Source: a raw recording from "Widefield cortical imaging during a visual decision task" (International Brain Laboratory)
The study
Widefield calcium imaging of the dorsal cortex in awake, head-fixed mice that turn a wheel to report which side a grating is on. Contrast varies; trials end in reward or error.

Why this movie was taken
It is one of several similar recordings from different mice, not chosen for what it shows; it may be uneventful. Left panel: fluorescence under 470 nm light. Right panel: change from the excerpt's mean (mid-grey none, white +6%, black -6%), not corrected for blood flow, so vessel and blood-volume changes can appear as signal. One contrast for the whole movie. 417 frames, 0 to 40.0 s (about 0.1 s apart). Scale, orientation, mouse line and indicator are not recorded. Grating onset, side, contrast (feedback): 0.8 s left 12.5% (error 1.0); 5.0 left 100% (reward 5.3); 7.8 left 6.25% (reward 8.1); 11.1 left 6.25% (reward 11.4); 14.6 right 100% (reward 14.8); 17.9 left 6.25% (error 18.1); 21.8 left 100% (reward 22.1); 25.1 left 100% (reward 25.4); 28.7 left 6.25% (error 28.8); 32.8 right 6.25% (error 33.0); 37.1 left 12.5% (error 37.3).

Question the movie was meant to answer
Does fluorescence across the dorsal cortex change around grating onset, wheel response and feedback, and if so where, when, and does it differ with side, contrast or outcome?

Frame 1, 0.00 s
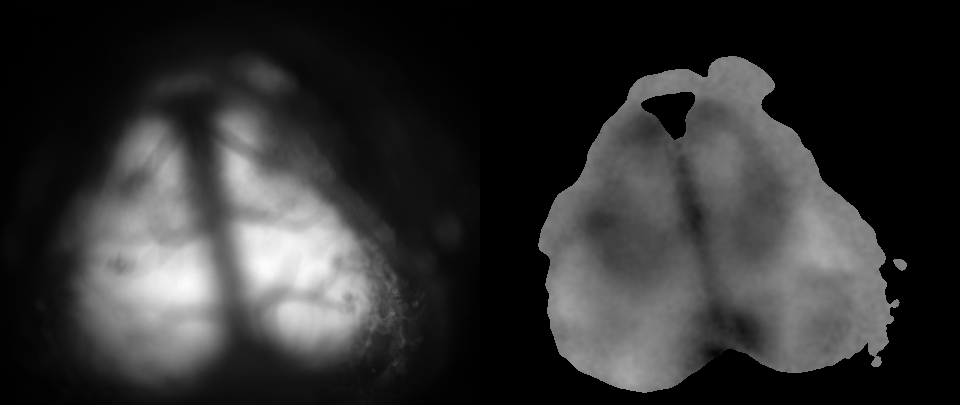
The two hemispheres of dorsal cortex lie on either side of the superior sagittal sinus, whose blood absorbs light and leaves a dark midline, with branching surface vessels crossing the bright tissue. The narrow end is probably frontal and the broad end posterior, which would put motor areas at the front, somatosensory areas in the middle and visual and retrosplenial areas at the back. A calcium indicator, presumably in neurons, brightens as calcium enters during spiking, so each patch reports the pooled activity of many cells and their processes. Gratings on one side should first drive the opposite visual cortex. Wheel turning, licking and feedback would be expected to recruit motor and somatosensory areas, often in both hemispheres.

At this moment, 0.8 s before the first grating, the cortex is already unevenly active. Broad mid-hemisphere territories on both sides, probably somatomotor, sit below their excerpt average, while lateral and posterior cortex is close to its own. This rough bilateral symmetry suits a shared behavioural state, perhaps relative stillness, though the animal's movement is not visible. The strongest deficits follow the sinus and its posterior end, where greater blood absorption is a likelier cause than quiet neurons; blood volume may also contribute to the cortical dimming.

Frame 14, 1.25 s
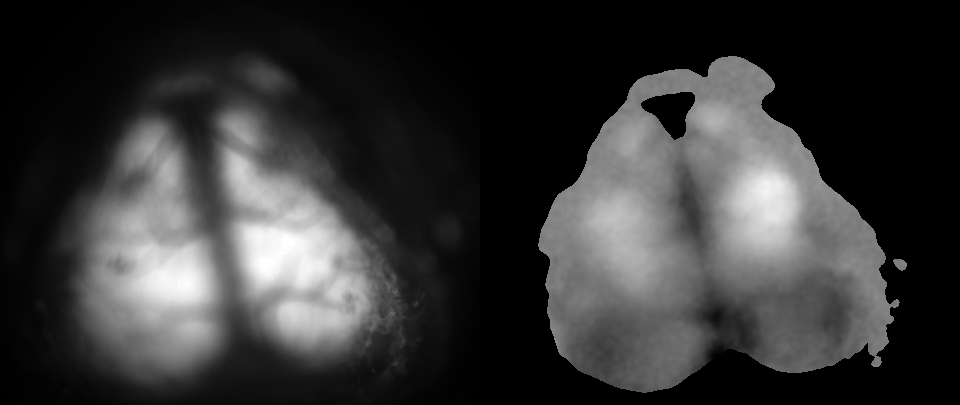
Mid-hemisphere cortex on both sides, probably limb somatomotor, switches from below its average to well above it just after the mouse's fast error choice, and about twice as strongly on one side. The stronger patch is only beginning to emerge around the feedback at 1.0 s and is prominent by 1.25 s. This timing suits calcium entry from wheel-turn commands and returning touch and limb signals, with the side difference perhaps reflecting unequal paw use. The error cue or arousal could also contribute, and movement is not visible. Small frontal patches brighten weakly, perhaps secondary motor cortex.

Posterior, presumably visual, cortex rises slightly under the vessel flash and then dims on both sides by 1.25 s, so the 12.5% grating evokes no clear one-sided response. Lower activity or blood absorption could explain the dimming.

The sinus and its branches darken before the grating, start to lighten at 0.87 s, flash by 0.96 s and recover by 1.25 s. That is too brief for a neural or ordinary blood-volume response, and it begins slightly before the error, so the turn itself is a likelier trigger than the feedback. The brain does not move sideways and dim tissue beside the cortex barely brightens, which favours a shift in depth or a brief emptying of the veins over sideways slip or stray light.

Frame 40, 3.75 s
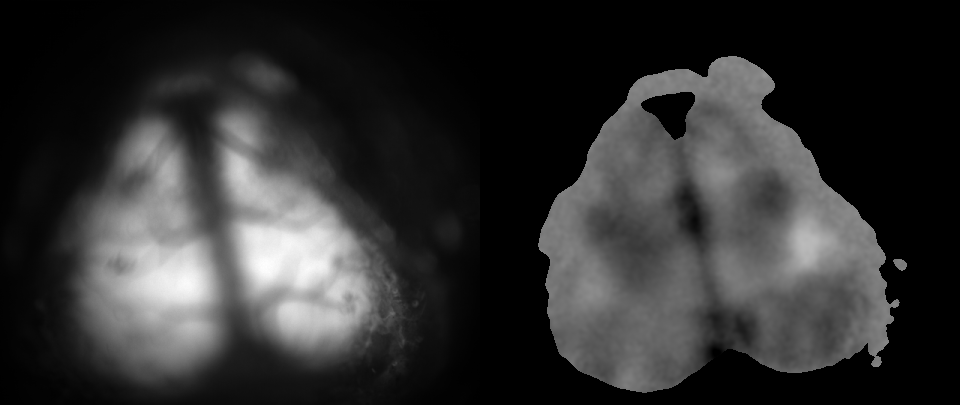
The movement-related burst in presumed limb somatomotor cortex is short: both hemispheres fall to near their average by 1.63 s and clearly below it by 2.12 s, with partial recovery by 3.75 s. Neurons probably stop firing as the action ends, and indicator calcium clears. Because the dimming includes the site of the strongest burst, delayed blood inflow absorbing light may deepen it, although these territories were also low before the trial.

Posterior, presumably visual, cortex does the reverse, brightening on both sides by 2.50 s and then subsiding. Its bilateral spread and delay of more than a second after onset argue against a simple response to the left grating; arousal or a state shift is likelier.

From 2.50 s, one hemisphere sustains a patch lateral to limb cortex, probably barrel cortex. A weaker medial frontal patch, strongest around 2.88 to 3.37 s, accompanies it, perhaps reflecting whisking through connected sensory and motor areas, though whiskers are not visible.

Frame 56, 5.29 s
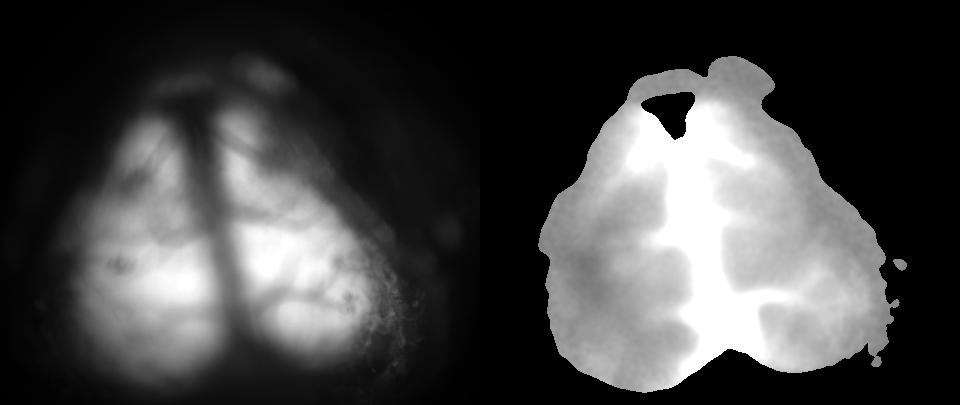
Presumed limb somatomotor cortex fires again with no grating or feedback to trigger it, so a spontaneous movement between trials is likely. Patches appear in both hemispheres by 4.04 s and stand out at 4.13 to 4.23 s, less one-sidedly than in the first burst, then fade by 4.81 s. This makes movement a better explanation for that first burst than the error cue. The presumed barrel patch outlasts the burst, so it appears to be separately driven.

By 5.00 s limb cortex and the sinus have dimmed, about a second after the burst. That delay suits blood inflow absorbing light as well as neurons quieting.

The sinus and its branches flash at 3.94 s and again at 5.29 s, near reward. The first has no task event and immediately precedes limb activation, which favours brain displacement during movement; dim outer margins change little, arguing against uniform stray light.

As the second flash builds, from 5.19 to 5.29 s, posterior cortex of one hemisphere brightens about 1 to 3% more than its mirror site. This could be visual cortex beginning to answer the 100% left grating, but a flashing vein crosses that region and similar imbalances arise without a grating. No distinct limb burst is visible yet.

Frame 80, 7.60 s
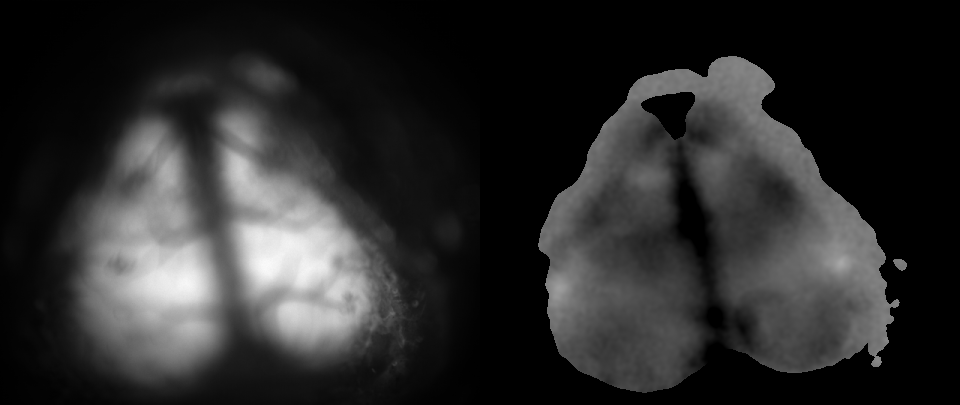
After the reward, presumed limb somatomotor cortex fires strongly in one hemisphere. Its lateral part peaks near 9% between 6.35 and 6.54 s, over a second after feedback, is still bright at 6.83 s and fades by about 7.1 s; the mirror site reaches only about 2%. A movement of the opposite forelimb is likely, with wheel or paw repositioning possible. Frontal and anterolateral cortex brightens earlier, on both sides, at 5.67 to 6.06 s, which suits licking, though vessel signal overlaps it.

The sinus stays bright until about 6.35 s, pulsing every 0.3 s or so, so this episode is not the brief flash I described earlier. Repeated brain displacement or venous volume change with each bout of licks fits better, although frames 0.1 s apart would blur single licks.

Posterior cortex stays about 1 to 3% brighter in one hemisphere than at its mirror site until about 5.6 s, then dims on both sides. That is a candidate visual response to the 100% left grating, but not a secure one, because ongoing activity produces imbalances of similar size.

By 7.60 s mid-hemisphere cortex and sinus have darkened, resembling the state before the first grating. This task normally requires a still wheel before onset, so quieter motor cortex plus delayed blood inflow is plausible. Small lateral posterior patches on both sides are spared.

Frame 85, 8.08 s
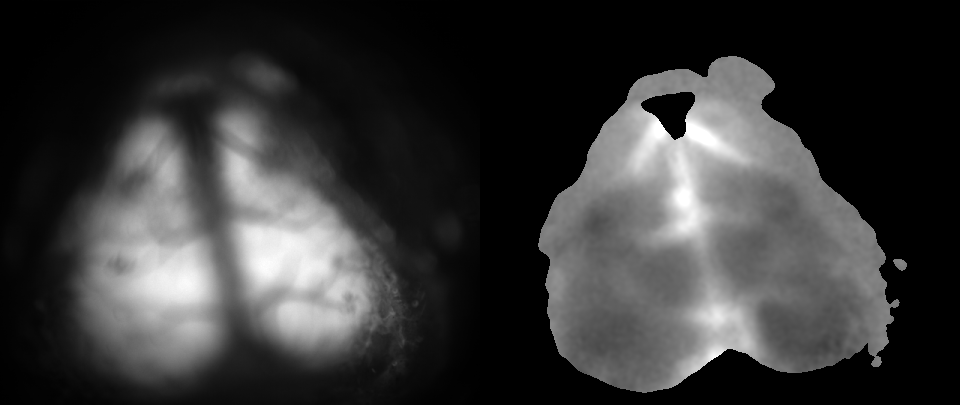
The mouse is responding to the faint left grating (onset 7.8 s, reward 8.1 s), but no clear one-sided visual response appears. Posterior cortex dims slightly on both sides by 7.98 s, and the small lateral posterior patches fade. At 6.25% contrast any evoked spiking may be too weak to stand out from ongoing activity.

Presumed limb somatomotor cortex sinks bilaterally to its lowest around 7.88 s, consistent with the quiet state around onset, then recovers but stays below average at 8.08 s. No distinct limb burst has begun.

The sinus and its frontal branches stay very dark to 7.88 s, lighten by 7.98 s and flash at 8.08 s. Since lightening starts before reward, the wheel turn is a likelier trigger than feedback. Vessels brighten along both sides without a paired dark edge, which fits a depth shift or blood leaving the veins better than sideways slip. Some of the cortical rebound may share that cause.

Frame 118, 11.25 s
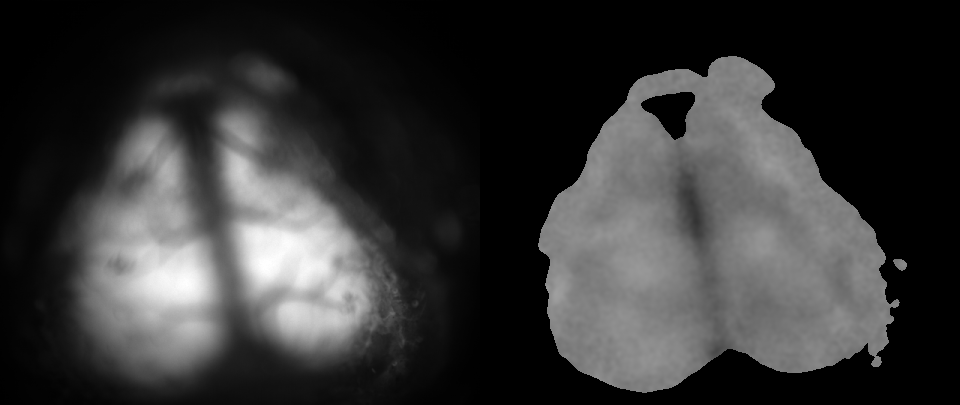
After the reward, presumed limb somatomotor cortex becomes active on both sides at 8.27 to 8.46 s, but only one hemisphere sustains it. Its compact patch stays bright at 8.65 s, when the counterpart is fading, and persists at 9.13 s after the sinus has returned to near average, so neuronal calcium is likelier than vessel displacement. The sinus stays extremely bright from 8.17 to about 8.9 s, and as after the first reward its signal outlasts a brief flash; licking-related brain motion or a venous volume change could explain this.

Posterior cortex in the same hemisphere brightens around 8.9 to 9.1 s, more than a second after the faint grating and so too late for an onset response.

At 9.33 to 9.52 s the compact limb patch fires again, at nearly 8% its strongest, while both hemispheres brighten broadly, then dim by 10.19 s. A second movement with a brief rise in arousal is plausible, with blood-volume changes contributing.

From 10.48 to 10.77 s the opposite limb site is the stronger one, perhaps because the other forepaw moves, while sinus and frontal cortex darken. This shortly precedes the 11.1 s grating, so the deep limb dimming I linked to stillness is not a fixed pre-grating state. At 11.25 s, 0.15 s after the faint left grating, cortex is near average, without a distinct one-sided visual response.

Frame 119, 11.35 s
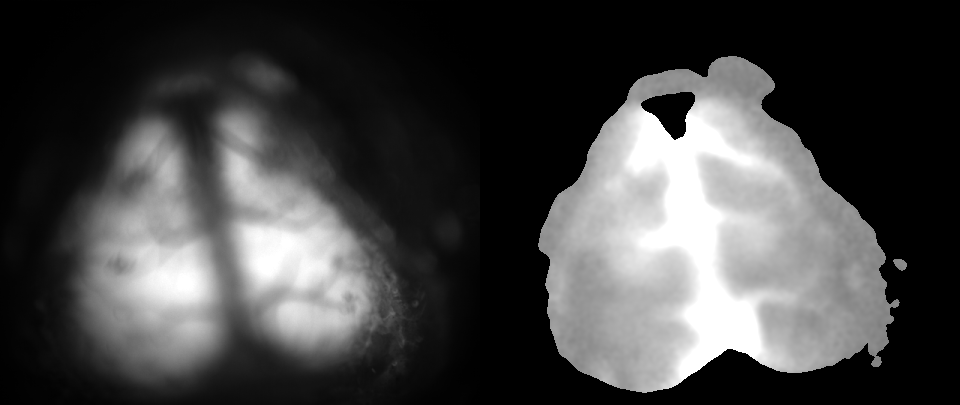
The brain most likely shifts in depth, or its veins briefly empty, as the mouse turns the wheel. The sinus has started to lighten by 11.25 s, before the 11.4 s reward, and within one more 0.1 s frame it and the veins draining into it go far above average along both hemispheres, while the dim frontal margin barely changes and the vessels do not move sideways. Vessels hold no neurons, and blood volume seldom changes this fast, so displacement or a brief emptying of veins under pressure fits better than firing. Similar flashes came within about 0.1 s of the feedback at 1.0, 5.3 and 8.1 s, after error as well as reward. That favours the wheel turn over reward or licking, as does the 3.94 s flash without a task event.

Cortex between the veins also rises modestly on both sides. Slightly brighter mid-hemisphere patches could be limb somatomotor neurons starting to fire, but they adjoin flashing branches, so I cannot separate the two. Presumed visual cortex shows no distinct one-sided response 0.25 s after the faint left grating.

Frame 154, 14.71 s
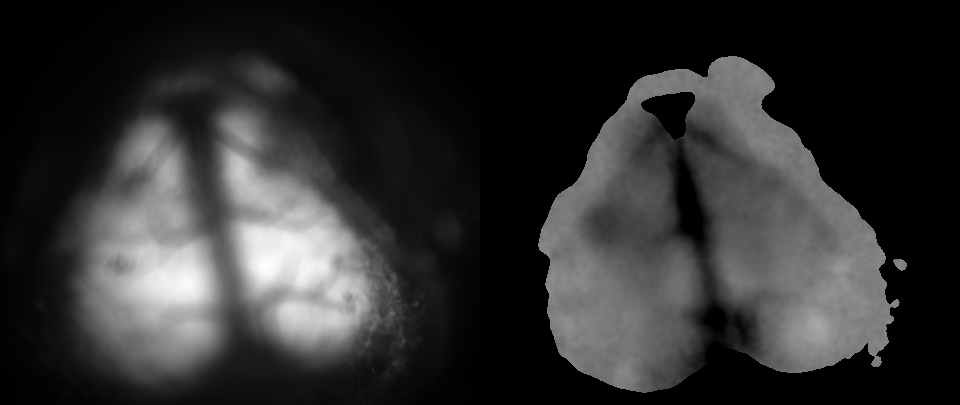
Limb somatomotor neurons, mainly in one hemisphere, probably fire after the reward: a lateral patch reaches about 6% at 11.6 to 11.8 s, roughly twice its mirror, and is gone by 12.1 s. The venous signal meanwhile separates into two phases. Side branches recover by 11.92 s, but the sinus stays very bright to about 12.6 s, over a second after reward. It also outlasted the flash after the two earlier rewards but not the first error, so licking probably sustains this phase, even if the wheel turn starts the flash.

Medial parietal or retrosplenial cortex then brightens on both sides around 12.9 s, perhaps through arousal or blood leaving the tissue. A compact posterolateral patch, probably lateral visual or neighbouring sensory cortex, lights up in one hemisphere at 13.0 to 13.5 s with no grating shown, so such spots belong to ongoing activity.

At 14.04 to 14.13 s presumed limb somatomotor cortex activates in the hemisphere opposite to the earlier burst while the sinus darkens. A forelimb movement is likely; the patch is gone by 14.71 s.

At 14.71 s, 0.1 s after the 100% right grating, a small, weak posterior patch is brighter in the hemisphere that held the 14.1 s limb patch. It was already present at 14.4 to 14.5 s, before onset, so it is not evoked by this grating.

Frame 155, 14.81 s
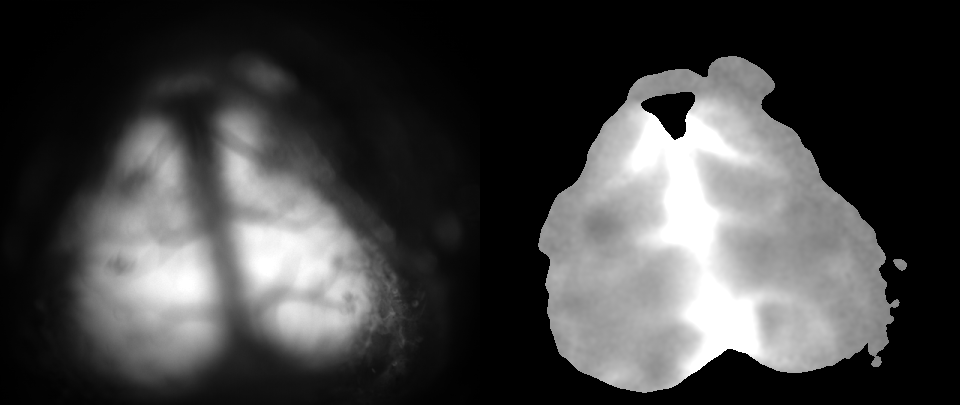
The brain probably shifts under the window again as the mouse completes its response to the right grating. Within one 0.1 s frame, at about the 14.8 s reward, the sinus, its posterior end and its draining veins go from well below average to far above it in both hemispheres, while the dim frontal margin changes little. A wheel turn for a right grating should be opposite to that in the earlier rewarded left trials, yet the venous pattern is similar. This fits depth displacement or pressure-driven emptying of veins better than sideways slip.

Cortex between the veins also rises on both sides to near average, too broadly and abruptly to credit to spiking alone. Presumed limb somatomotor neurons show no distinct burst; one lateral site stays dimmer than its surroundings. The possible one-sided visual patch has not clearly strengthened 0.2 s after onset and stands out less as nearby tissue brightens, so a response to the 100% grating remains unconfirmed.

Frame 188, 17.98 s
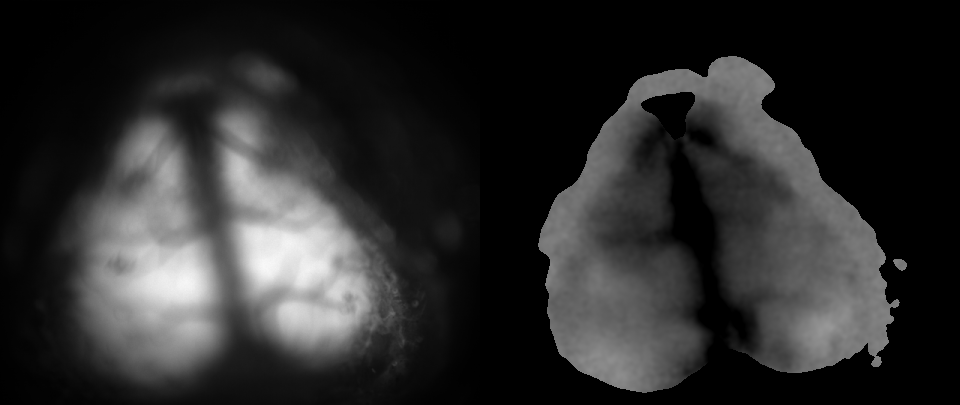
Limb somatomotor neurons in one hemisphere probably fire after the reward, for a movement of the opposite limbs. The region that was still dim at 14.81 s is broadly bright by 15.38 s, while the mirror site barely responds. By 15.87 s activity has narrowed to a compact, more posterior and medial patch, perhaps shifting from forelimb toward hindlimb or trunk cortex. The patch outlasts the venous signal: the sinus is fading at 15.87 s and dark by 16.35 s, yet the patch remains, which supports calcium over vessel displacement.

Posterior cortex of the same hemisphere gains about 3 to 4% on its mirror site by 15.0 to 15.2 s and stays bright past 16 s. This is the opposite side to the one favoured after the 5.0 s left grating, as contralateral visual drive would predict for a right one. It remains only suggestive, because it outlasts the trial and shares its hemisphere with the limb burst.

A slight venous lightening at 17.1 to 17.2 s has no task event, perhaps a small movement. Cortex dims on both sides around this time, and the sinus is darkest at 17.9 s. This again suits stillness plus blood inflow. At 17.98 s, only 0.1 s after the faint grating, it is too early to judge a visual response.

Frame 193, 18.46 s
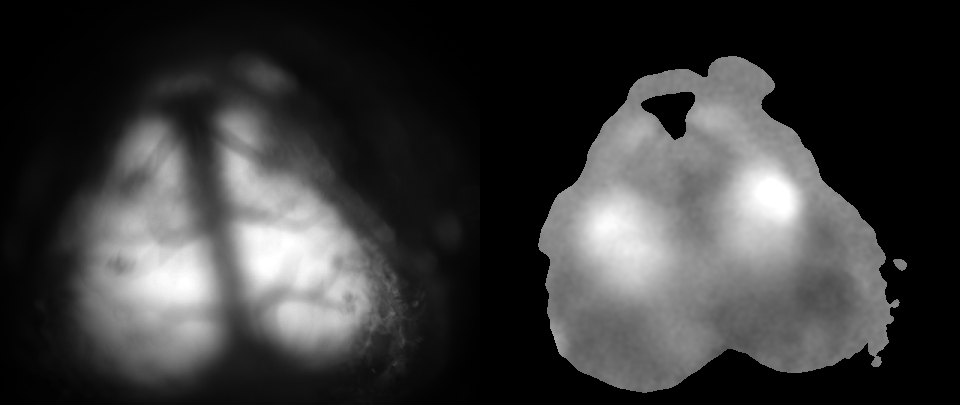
Limb somatomotor neurons in both hemispheres probably fire with the wheel turn and the touch and limb signals it returns. The patches emerge at 18.17 to 18.27 s, around and just after the 18.1 s error, are strong by 18.37 s, and stay bright at 18.46 s once the sinus is back near average. That separation makes calcium a much better explanation than vessel displacement. One patch is compact and more anterior and lateral; the other extends further back, perhaps because different limb areas are engaged on each side. The first error had a similarly prompt burst, but two trials cannot separate error from movement.

The sinus starts lightening by 18.08 s, flashes by 18.17 s and recovers within about 0.3 s. It again lacks the prolonged phase seen after rewards, which strengthens the idea that licking sustains it.

Presumed visual cortex falls below average on both sides by 18.46 s, showing no one-sided response to the faint left grating. Reduced firing or blood absorption could contribute.

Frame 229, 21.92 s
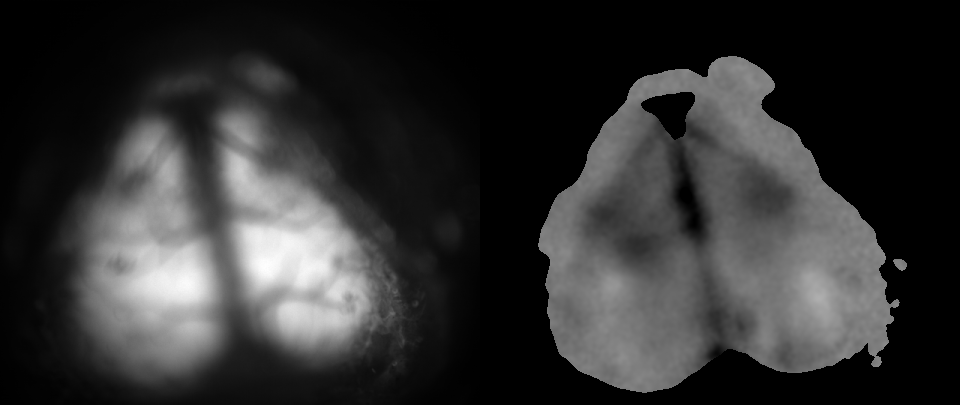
Presumed limb somatomotor cortex switches off after the error and then sinks below its average at the same sites that fired. The burst is gone by 19.04 s, and dark patches matching it on both sides persist from 19.62 to 20.19 s. That location and one-second delay suit local blood inflow absorbing light, added to reduced firing. The sinus stays dark throughout, with no prolonged bright phase, so this second error again fits licking as its cause.

At 20.19 s, medial frontal and medial parietal or retrosplenial strips brighten weakly on both sides. Elsewhere such midline areas can be coactive during quiet rest, so an internal state shift is plausible. By 20.77 s limb cortex rises modestly while posterior cortex dims, perhaps with a small movement. Limb cortex then sinks again, to about 6% below average in one hemisphere, as the sinus reaches its darkest at 21.6 to 21.7 s, just before the grating.

At 21.92 s, 0.1 s after the 100% left grating, posterolateral patches are faintly bright on both sides, stronger on one. That stronger side was already bright at 21.35 s, so it is not yet evidence of a visual response.

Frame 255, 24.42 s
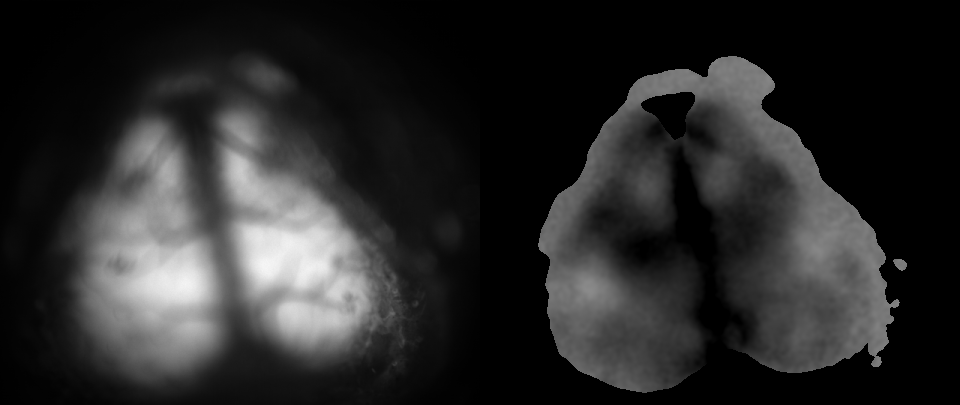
Licking is the likeliest reason the brain or its veins shift for so long after this reward. The sinus is extremely bright at 22.31 s, still bright at 22.79 s while its side branches recover, and back near average by 23.17 s. The fifth reward thus repeats the prolonged phase missing after both errors.

Limb somatomotor neurons in both hemispheres probably fire too, since their patches outlast the vessel signal at 23.17 s. One side is broad, while the other has two compact spots, perhaps separate forelimb and hindlimb areas. Activity spreads diffusely by 23.56 s, then limb cortex and sinus darken deeply by 24.42 s, again suiting quieter neurons plus delayed blood inflow. A patch posterolateral to limb cortex in one hemisphere persists, possibly barrel or higher visual cortex, too late to be an onset response.

The more active posterolateral side at 21.92 s stays slightly brighter than its mirror at 22.31 s, but a flashing vein adjoins it, so a visual response to the 100% grating remains unconfirmed.

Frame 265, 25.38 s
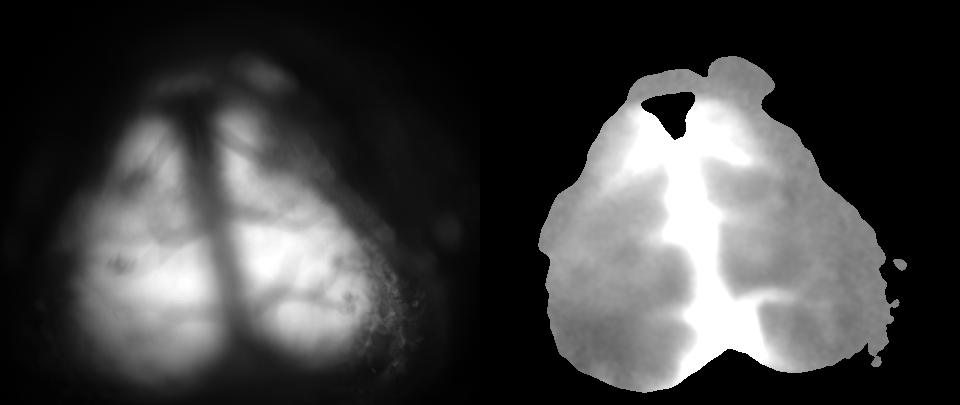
Limb somatomotor neurons probably stay quiet as the mouse holds still before the grating, with delayed blood inflow deepening the loss. Their territories are darkest on both sides around 24.62 to 24.71 s, then partly recover by 25.10 to 25.19 s. The sinus keeps darkening, to about 11% below average at 25.10 s, the deepest of the movie so far, which suits slow venous filling or slight displacement, opposite to the later flash.

The patch posterolateral to limb cortex, possibly barrel or higher visual, dims and then rebrightens at 24.90 s with a weaker counterpart across the midline. Both precede the 25.1 s grating and fade by 25.19 s, so they reflect ongoing activity rather than a stimulus response.

By 25.38 s the sinus and its draining veins flash strongly, at about the reward; the rise has begun by 25.29 s, too early for reward licking to have started it, so the wheel turn remains likelier. Cortex between the veins rebounds broadly, without a distinct limb burst. Posterior cortex in one hemisphere gains about 2% more than its mirror site nearly 0.3 s after this 100% left grating, the same side favoured after the 5.0 s left grating. That repeat suits contralateral visual drive, but the flash and uneven recovery from the preceding dark state could also produce it.

